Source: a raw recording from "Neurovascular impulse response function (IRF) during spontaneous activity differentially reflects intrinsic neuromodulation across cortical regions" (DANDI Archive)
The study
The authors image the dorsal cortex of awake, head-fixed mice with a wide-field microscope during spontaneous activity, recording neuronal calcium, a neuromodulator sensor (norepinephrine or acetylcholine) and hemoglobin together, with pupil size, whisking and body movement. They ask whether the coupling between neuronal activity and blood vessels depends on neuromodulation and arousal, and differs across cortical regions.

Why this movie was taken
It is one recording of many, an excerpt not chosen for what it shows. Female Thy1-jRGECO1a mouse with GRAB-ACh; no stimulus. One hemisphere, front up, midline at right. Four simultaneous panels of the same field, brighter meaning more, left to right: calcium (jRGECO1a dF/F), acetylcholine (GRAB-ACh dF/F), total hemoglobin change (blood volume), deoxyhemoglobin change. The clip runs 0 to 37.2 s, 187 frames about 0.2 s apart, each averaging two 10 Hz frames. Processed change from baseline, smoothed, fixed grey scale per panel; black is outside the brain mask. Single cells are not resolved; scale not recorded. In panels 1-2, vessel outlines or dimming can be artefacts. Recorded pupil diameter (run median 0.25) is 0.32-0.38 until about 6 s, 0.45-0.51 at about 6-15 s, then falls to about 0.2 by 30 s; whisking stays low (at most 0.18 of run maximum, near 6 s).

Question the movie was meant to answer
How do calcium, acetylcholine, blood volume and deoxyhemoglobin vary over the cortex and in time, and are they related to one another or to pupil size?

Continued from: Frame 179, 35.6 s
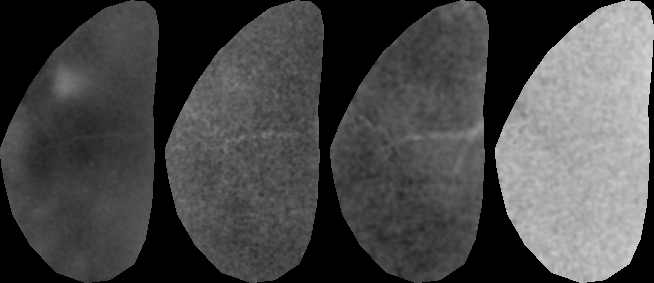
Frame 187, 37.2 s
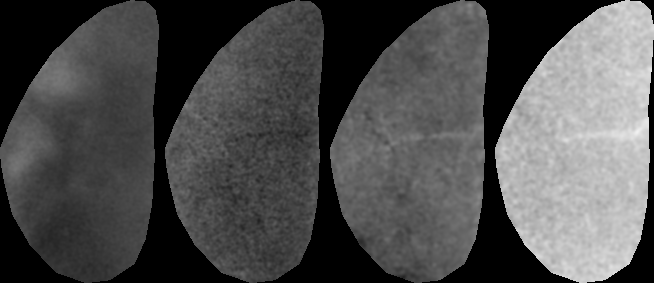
The cortex drops into a near-global neuronal silence and rebounds out of it as its oxygen-poor phase peaks. The sensorimotor focus is gone by 35.8 s, and by 36.2 s only lateral cortex stays weakly active, with mean calcium at its lowest of the recording. At 36.4 s excitatory neurons surge laterally and along the medial cortex while anterolateral cells stay quiet, the largest single step of the clip; a sensorimotor focus returns at 36.6 s, and activity contracts to anterolateral and lateral patches by 37.2 s. This resembles the alternation of synchronized quiet and active states described at low arousal, though motion may exaggerate the step: blood volume loses its midline and vein signal for that one frame.

Deoxyhemoglobin peaks at 36.2-36.8 s, with draining veins still strongly deoxygenated as tissue eases, while blood volume rises almost everywhere by 37.0-37.2 s. The rebound may contribute, but the breadth favours shared vascular tone.

GRAB-ACh rises medially at 36.4-36.6 s despite high deoxyhemoglobin, which would dim it, then falls: a brief release is possible, as are motion or crosstalk.

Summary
In this cortex, excitatory activity is fast and regional, blood volume follows it slowly in many places, and oxygenation and acetylcholine shift mostly across the whole hemisphere. A brief global burst at 0.6 s was followed by central filling by 1.2-1.4 s. GRAB-ACh rose from 4.2 s, before the larger pupil dilation, and central neurons activated from 6.4 s to a plateau lasting to 11.8 s. Arterial branches, probably of the middle cerebral artery, filled by 8-9 s, and posterior cortex filled after its own calcium rise. After calcium collapsed near 12 s, the central hyperemia outlasted it by about a second and still outlined that territory at 14.0 s.

Broad steps of calcium and GRAB-ACh at 15.4, 20.4, 25.0-25.4, 30.0 and 34.2 s then alternated with lateral-frontal bursts. As the pupil constricted, GRAB-ACh sank, lowest near 28.2-28.4 s, and activity became more local and brief. Silencing near 22 s was followed by a local volume loss at 23-24 s. Deoxyhemoglobin kept swinging almost uniformly, with the transverse vein oxygen-poor near 14.4 s, at 27.4-29.6 and 32.2-33.6 s, and from 36.0 s. A near-global quiet at 36.2 s ended in a rebound.

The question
The movie answers this partly. Calcium varies most in space. Once the hemisphere-wide average is removed, blood volume follows local calcium best after about 1 s (r about 0.6), and after about 1.5 s in the large 6.4 s activation; still, some patches, such as the lateral one at 14.0 s, evoke no distinct hyperemia. Deoxyhemoglobin is nearly uniform outside the veins and hardly follows local calcium (r about -0.3), but it does follow whole-hemisphere calcium (r -0.8, best within 0.4 s). Other awake-mouse work likewise separates a local hemodynamic component from a global one that correlates with pupil size [PMC4922613].

GRAB-ACh and calcium averages rise and fall together (r 0.92), and in 1.5 s means both follow pupil size (r about 0.85), slightly better with the pupil one bin later; deoxyhemoglobin follows it inversely (r -0.76) and blood volume only weakly (0.38). GRAB-ACh also mirrors deoxyhemoglobin (r -0.89), as does its artefactual trace along the vein, so residual absorption could make much of its slow swing after 16 s, including the depth of the 28 s low. Absorption cannot explain the 15.4 s step, when deoxyhemoglobin barely moved. One arousal cycle and possible motion prevent a test of whether acetylcholine changes coupling.

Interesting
First, after 16 s deoxyhemoglobin troughs recur about every 4-5 s (16.2, 21.0, 25.8, 30.8 and 34.8 s), each 0.6-0.8 s after a broad calcium and GRAB-ACh step. The acetylcholine steps share one medial layout, whereas strong lateral calcium bursts, as at 19.0 and 28.8 s, bring none. Small fidgets or arousal pulses could drive neurons, cholinergic axons and flow together: whisking is slightly higher in or beside most of these moments, and cholinergic axons rise at facial movements in other work [PMC10238096]. The sequence is clear; the cause is uncertain, since vasomotion could pace it and motion could sharpen the steps. Record face video, respiration and blood pressure, add a ligand-insensitive sensor, and repeat over whole runs.

Second, the lateral arterial tree stands out at 14.0 s but is nearly absent at 27.6 s and at the end, even though bursts of similar calcium strength occur at 15.4 and 25.4 s. Arterial tone may depend on arousal beyond local activity. Confidence is low, because pupil and calcium fall together here; measure arteriole diameter by two-photon imaging across pupil states, matched for calcium, with cholinergic blockade.

Third, calcium repeatedly passes between lateral-frontal, sensorimotor and posteromedial cortex, as around 15.4-16.6, 24.8-25.4 and 28.4-30.4 s, with lateral bursts switching off and on within 0.2-0.4 s. Linked-network recruitment or travelling waves could explain it. Confidence is moderate for the sequences, low for mechanism; use faster motion-corrected imaging, phase maps and local silencing.

